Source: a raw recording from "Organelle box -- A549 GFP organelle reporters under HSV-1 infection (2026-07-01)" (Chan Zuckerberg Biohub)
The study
Live A549 human lung adenocarcinoma cells, each well carrying one GFP-tagged organelle marker, are filmed uninfected or infected with mCherry-tagged herpes simplex virus 1 (HSV-1) at MOI 3, on a spinning-disk confocal.

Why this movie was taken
It is one of 16 infected fields (well B1) filmed with this marker; 9 uninfected fields come from well A1. The collection records organelle reporters with and without infection; this field was not chosen for what it shows. Four panels of one field: top left, GFP-tagged NPM1 (nucleolus marker), a maximum projection that may not span the cells' whole depth; top right, label-free phase, one plane; bottom left, the virus's mCherry, which fills infected cells, one plane; bottom right, Hoechst (DNA), one plane. Seven frames, at 0, 3, 6, 9, 12, 15 and 18 h after virus was added; 0.351 µm per pixel. Cells can move, divide or detach unseen between frames. Fluorescence has fixed contrast, gamma 0.7, and the brightest parts can saturate; bleaching, drift and focus are uncorrected. Fields of one well may overlap and are not independent replicates.

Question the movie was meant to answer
No specific question is stated; do the NPM1 signal, DNA stain, cell shape or viral mCherry change over 18 h after HSV-1 is added, and if so when and in which cells?

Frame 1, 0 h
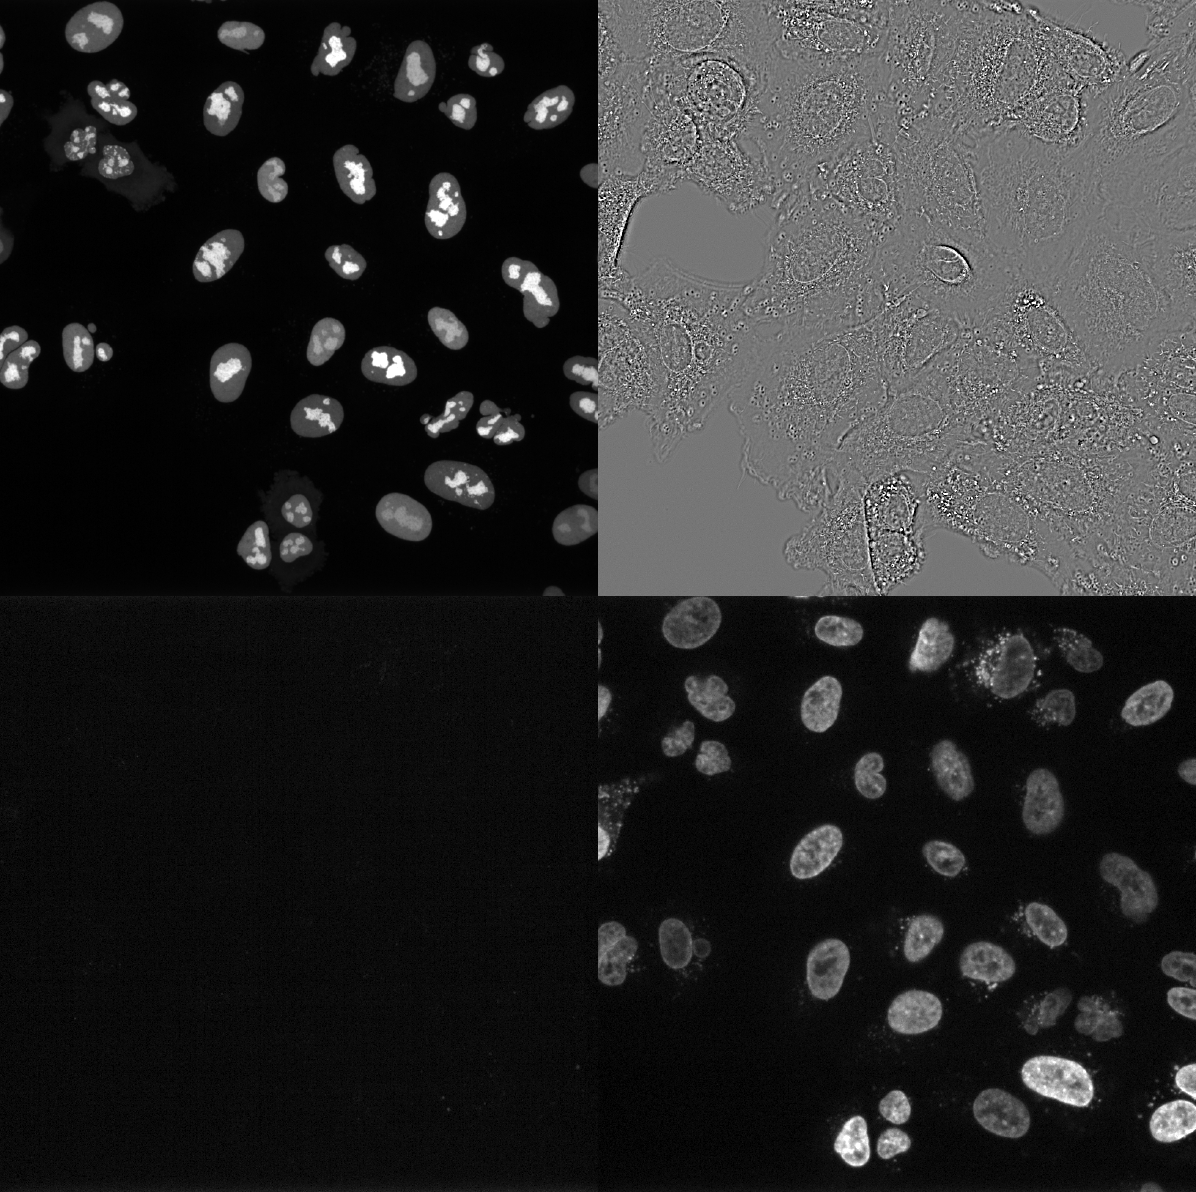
These A549 lung carcinoma cells are still in their pre-expression state: none shows viral mCherry above background, as expected when HSV-1 has only just been added and must still enter, deliver its genome to the nucleus and start transcription. NPM1 is an abundant protein of the nucleolus's outer granular component, where ribosomal subunits mature; it is held there by weak multivalent binding to rRNA and proteins, and exchanges with the nucleoplasm. Its distribution therefore reports how intact the nucleolus is. Here NPM1 is concentrated in large, often irregular nucleoli over a dimmer nucleoplasmic pool, so ribosome assembly sites look intact, although reporter level varies between cells.

Two pairs of small neighbouring nuclei hold several separate nucleoli and sit in a faint cytoplasmic NPM1 haze; they are probably daughters of recent divisions, re-importing NPM1 and rebuilding nucleoli. Hoechst shows textured interphase chromatin, with some lobed nuclei and a probable micronucleus, abnormalities that predate any viral effect. Phase shows mostly spread, attached cells around a few gaps.

HSV-1 replicates its DNA inside this same nucleus, and in other work its replication compartments displace chromatin and disturb nucleoli. The film can test whether NPM1 redistributes, and whether that follows mCherry cell by cell.

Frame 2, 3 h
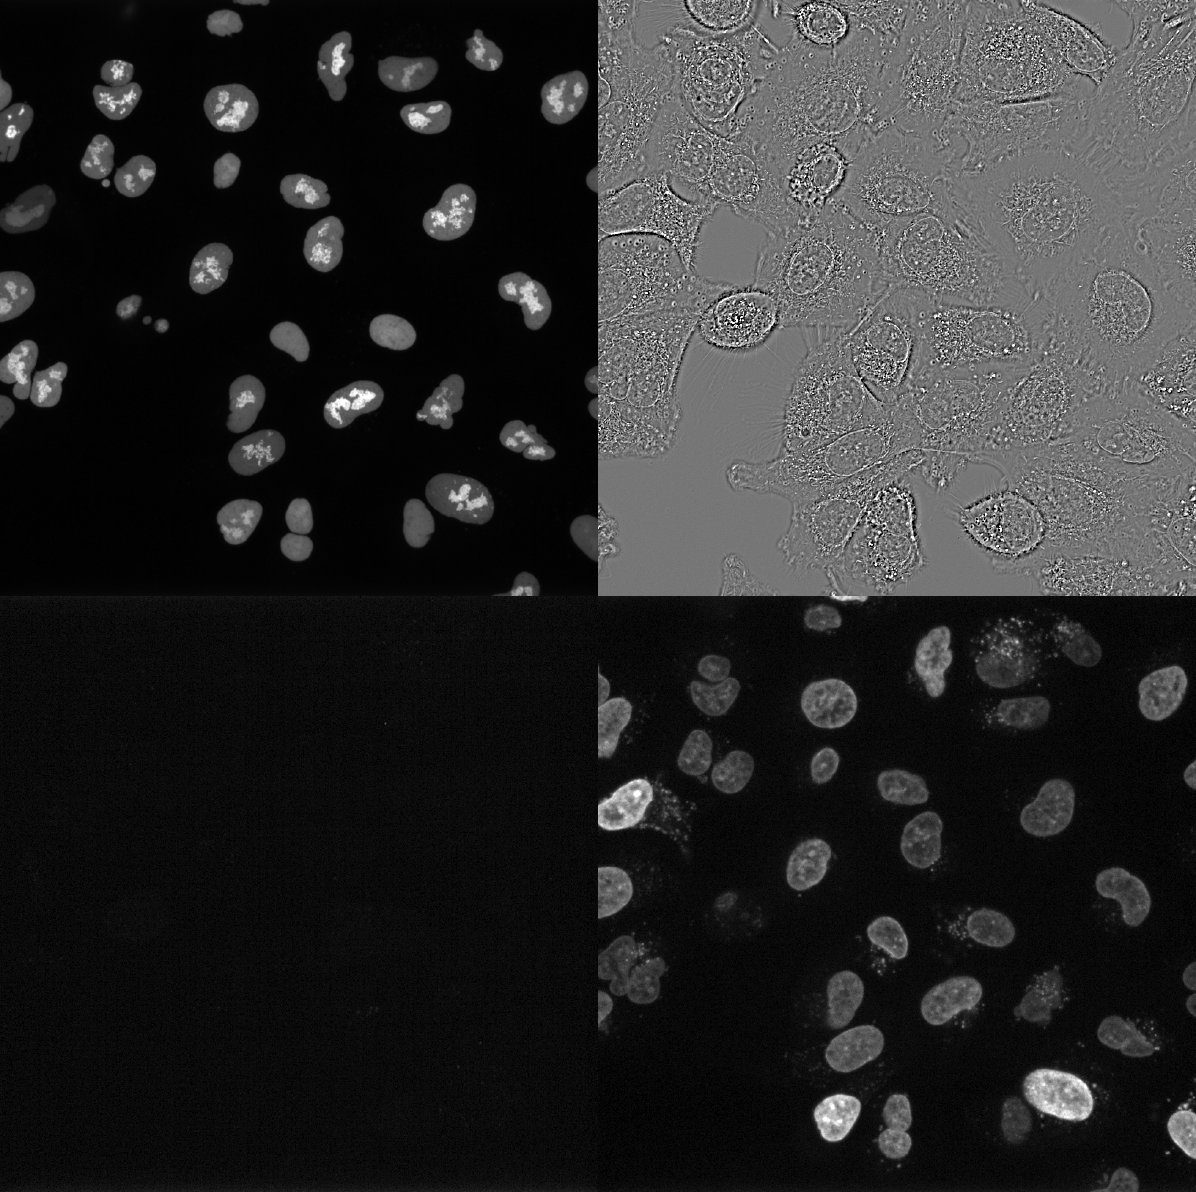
NPM1 is leaving the nucleolus before viral mCherry is clearly detectable. Many nucleoli that were solid at 0 h are now granular and lacy, and several nuclei show almost uniform NPM1, including the small lower pair whose separate nucleoli were distinct at 0 h. Most of the uniform nuclei are probably those that began with weak nucleolar contrast. A few, such as the large nucleus with the strong DNA stain, keep dense nucleoli, so timing differs between cells.

The loosening belongs to the infected well: a second infected field does the same, while nucleoli in three uninfected fields under the same imaging stay compact. Early HSV-1 infection is therefore a better explanation than Hoechst or light, although each condition is a single well. In other work HSV-1 disperses NPM1 (B23), and its UL24 protein alone is sufficient (PMC3019417); reduced rRNA synthesis could add to it. Hoechst shows no general chromatin displacement, so large replication compartments are not evident.

Both probable daughter pairs have lost their cytoplasmic haze, consistent with completed NPM1 import. A few cells are already rounding up. One shows a small nuclear body with two satellites, probably the cell that had micronuclei at 0 h, so this need not mean death. It and one cell with uniform NPM1 are at most marginally above mCherry background.

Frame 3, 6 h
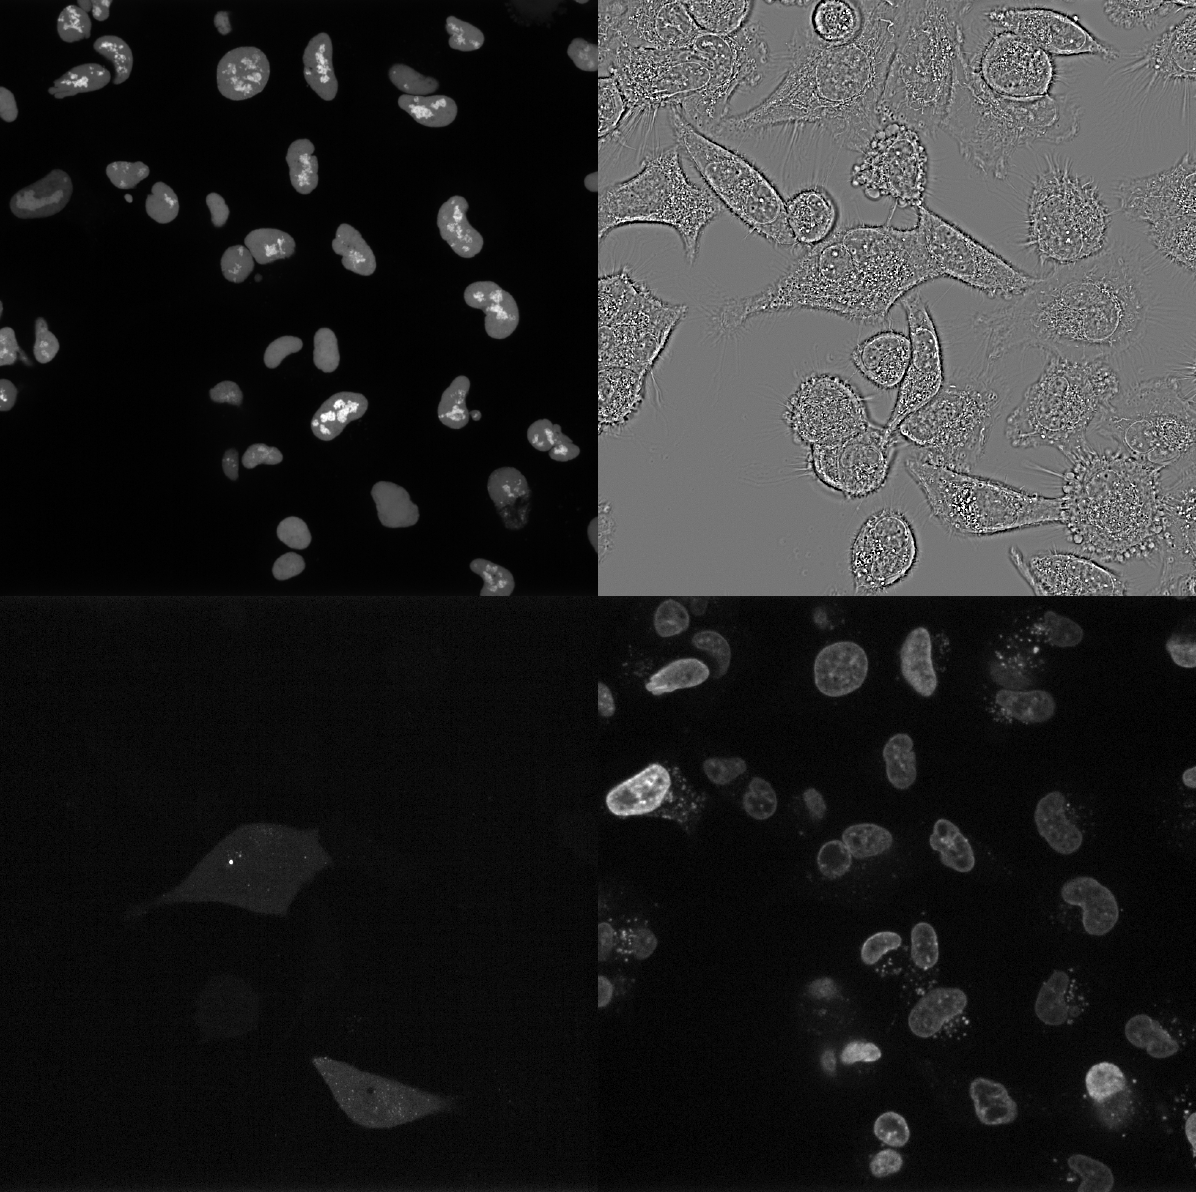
HSV-1 gene expression is now detectable, and several nuclei are remodelling in a way that suggests viral replication compartments. mCherry fills two spread cells and is just detectable in a rounded one. In the brightest, NPM1 is uniform and Hoechst is pushed to the nuclear rim. The lower nuclear pair also has diffuse NPM1 and rim-concentrated DNA, yet no clear mCherry, so nuclear change can precede detectable reporter. But the order is not strict: the other spread mCherry cell appears to hold two nuclei, one with rim-concentrated DNA and faint NPM1 flecks, the other keeping a compact nucleolar patch.

Cells have retracted widely, leaving gaps, fibres and rounded bodies, mostly without mCherry. Uninfected fields stay spread and keep filling their gaps over the same hours, so the retraction probably comes from infection acting before the reporter shows, rather than from dye or light.

The large strongly Hoechst-stained cell that kept dense nucleoli at 3 h has rounded and is blebbing. Its nucleus looks small and partly faded in both NPM1 and Hoechst, probably because rounding has tilted it and lifted part of it out of the imaged depth. Blebbing here does not establish death.

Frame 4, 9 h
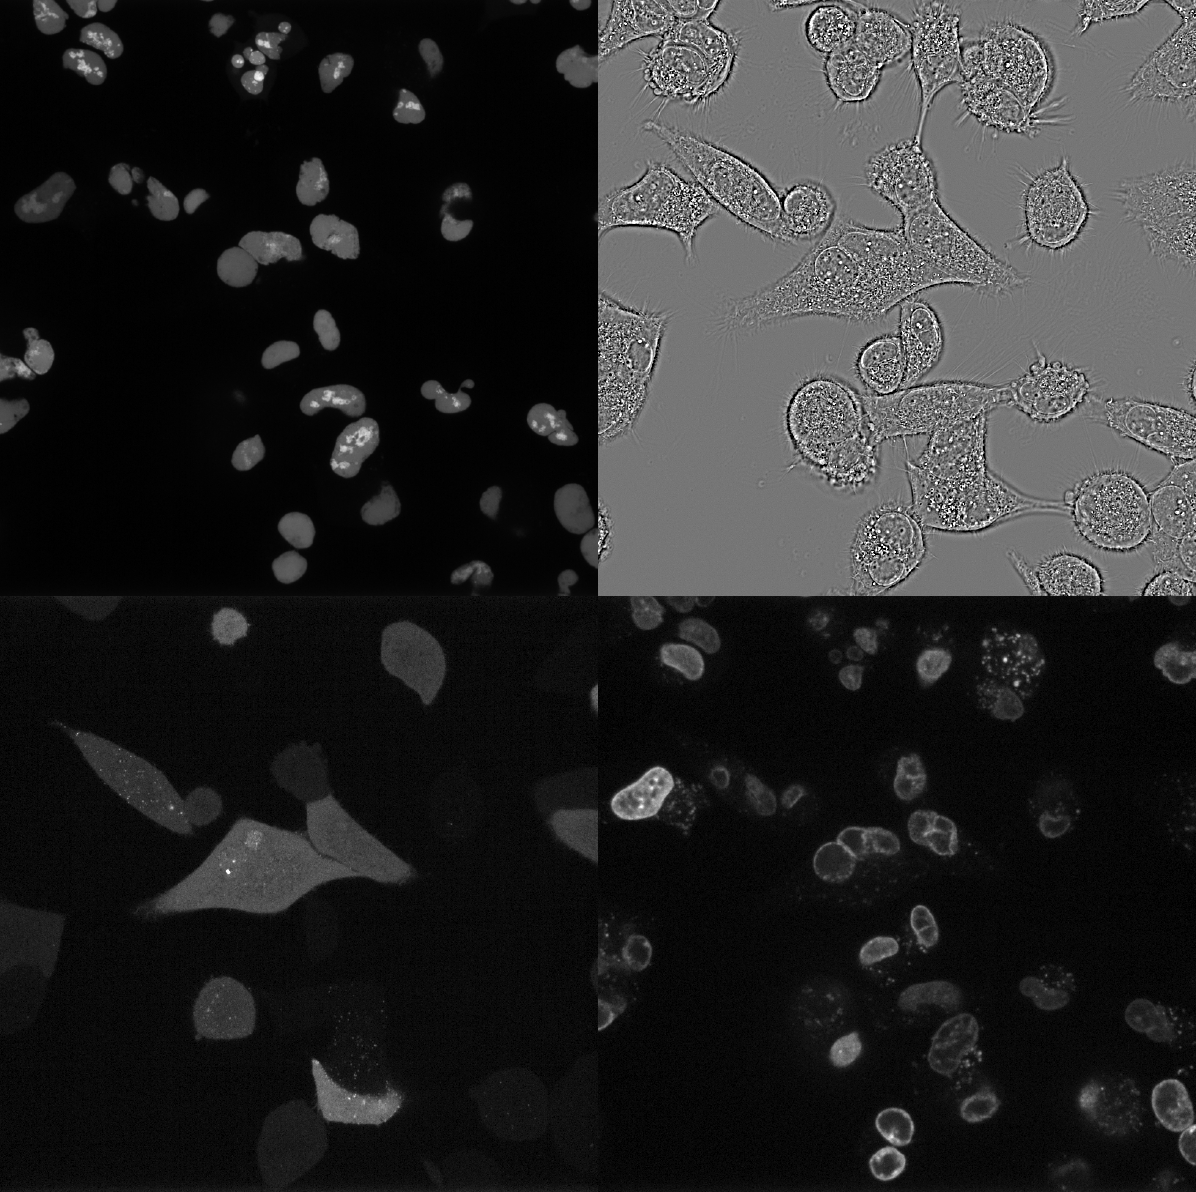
Viral gene expression is spreading through the population, and nuclear takeover now tracks it better: about half the measurable nuclei lie in mCherry-positive cells, at levels suggesting staggered infection, and those nuclei have far smoother NPM1 than negative ones. The clearest sequence is in the cell beside the large two-nucleus mCherry cell. At 6 h it had patchy nucleolar NPM1 and no reporter; now it expresses mCherry, its NPM1 is almost uniform, and Hoechst is confined to rims and septa around DNA-poor spaces, probably replication compartments pushing host chromatin aside. The lower nuclear pair, remodelled at 6 h without reporter, now shows weak mCherry, supporting nuclear change before detectable expression. Several mCherry-negative nuclei keep compact NPM1.

The brightest 6-h cell has contracted, and retraction continues elsewhere. The cell that blebbed at 6 h is now a smooth rounded cell with weak mCherry, so it survived. A large mCherry-negative nucleus near the top has become several small bodies with bright NPM1 patches, spread through two joined lobes of cytoplasm that carry an NPM1 haze. That haze matches the one around recent daughters, so failed or multipolar mitosis is more likely than apoptosis.

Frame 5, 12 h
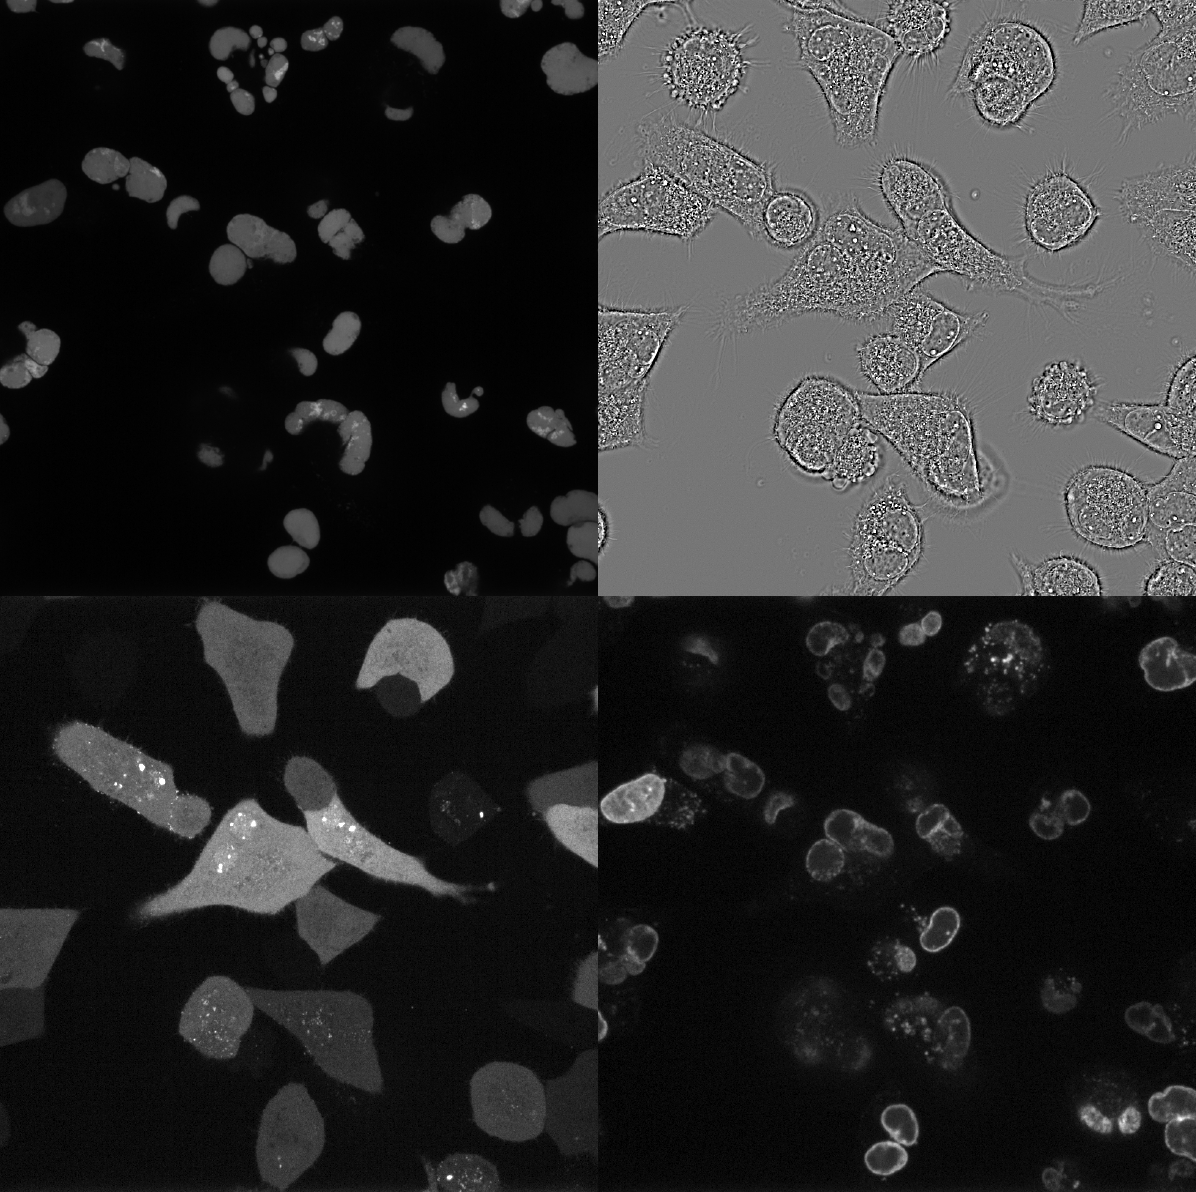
Viral gene expression now reaches most cells and keeps rising in those already positive, while nucleolar NPM1 continues to disperse. One cell links the two: the lower cell holding two nuclei with compact NPM1 at 9 h had almost no diffuse mCherry; it now expresses it, and its NPM1 is mostly nucleoplasmic with only remnants. Hoechst stays rim-concentrated around DNA-poor interiors, as expected if replication compartments persist. Nuclei with little mCherry more often keep patches, including the strongly Hoechst-stained one, which has a reduced but distinct nucleolar patch and no reporter.

mCherry puncta have enlarged in the large two-nucleus cell, its neighbour and the elongated cell. In the first two, most large puncta lie within the nuclear outlines, which favours viral or reporter assemblies in the nucleus. In the lower cell they lie between the nuclei among Hoechst-positive granules, more like lysosomes or other vesicles, so the puncta are probably not all one structure.

The brightest contracted 9-h cell has left the imaged plane; a blurred body at the edge of the lower cell may be it, rounded and loosely attached. The fragmented upper nucleus now lies in a spread mCherry-positive cell together with one larger nucleus. The small mCherry-positive rounded cell beside it at 9 h is no longer separate, so the two may have fused.

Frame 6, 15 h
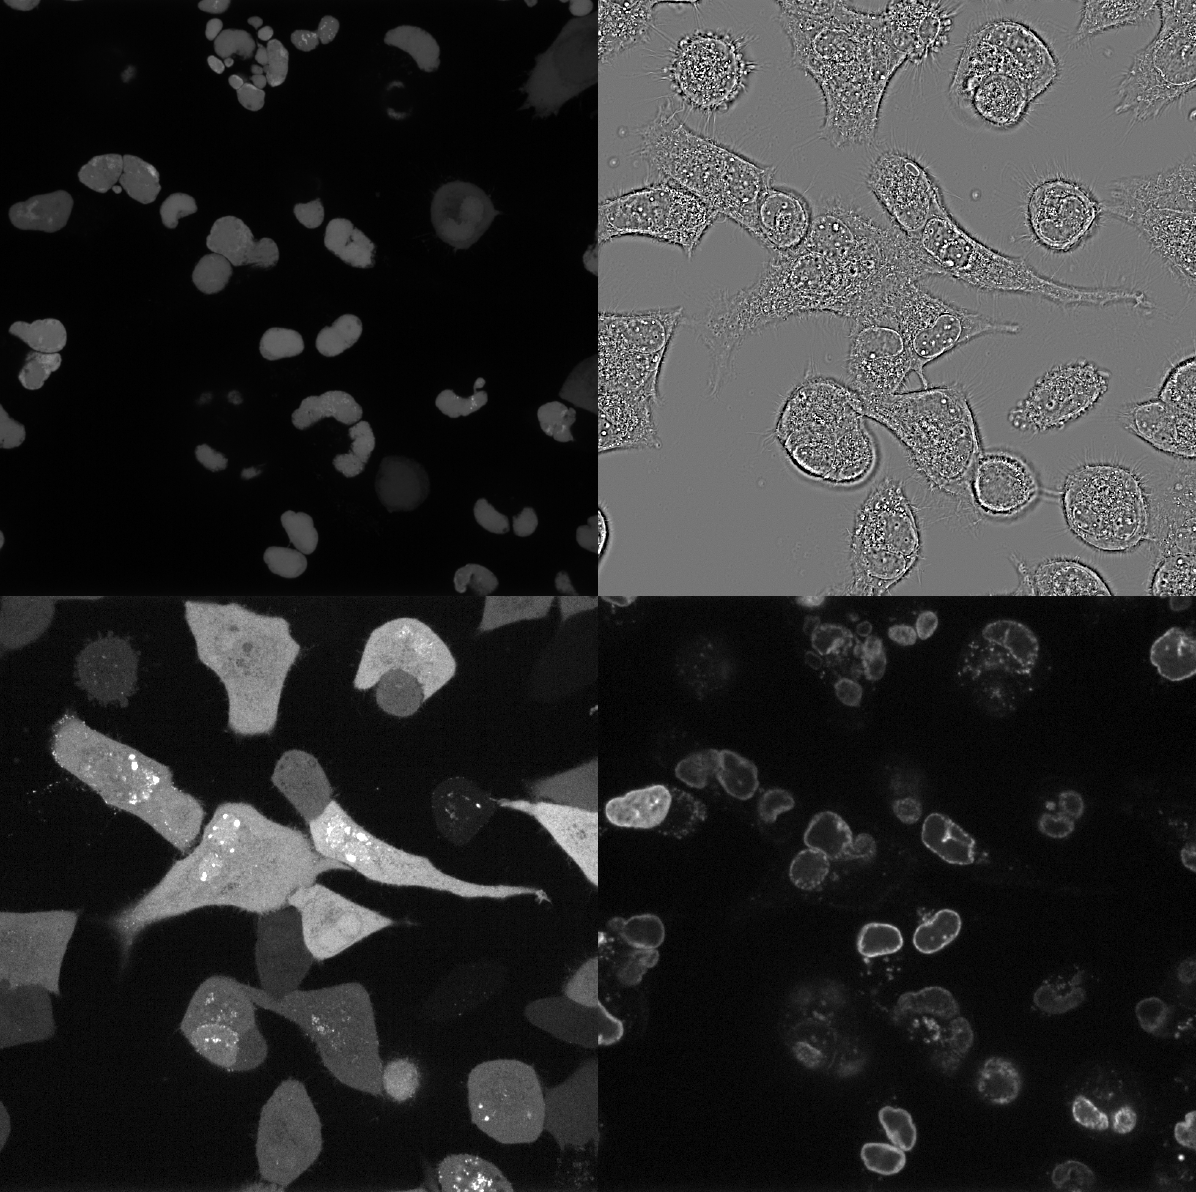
Some infected-well cells now fail to confine NPM1 to the nucleus, a step beyond nucleolar dispersal. In the rounded cell at right with sparse mCherry puncta, NPM1 was nuclear at 12 h and now fills the cell around its nuclear lobes; the spread cell at the upper right corner does the same, with its nucleus now slightly dimmer than its cytoplasm. Hoechst still outlines nuclei in both, so mitosis is unlikely. A leaky nuclear envelope or failing import would explain it, from late infection or early death. Both carry little mCherry, but a shrunken round cell with bright mCherry beside the lower two-nucleus cell also has diffuse NPM1, with Hoechst reduced to a granular ring, so the leak occurs at very different reporter levels. That round cell is new to the imaged plane and may be the contracted cell lost from view at 12 h.

Viral expression keeps climbing: the triangular cell brightens sharply, with mCherry now enriched over its bean-shaped nucleus, while puncta multiply in the elongated cell. The triangular cell's rounded neighbour has flattened and turned weakly mCherry-positive, with a Hoechst rim and diffuse NPM1. Another rounded, blebbing cell has elongated, so rounding is partly reversible rather than steady progress toward detachment.

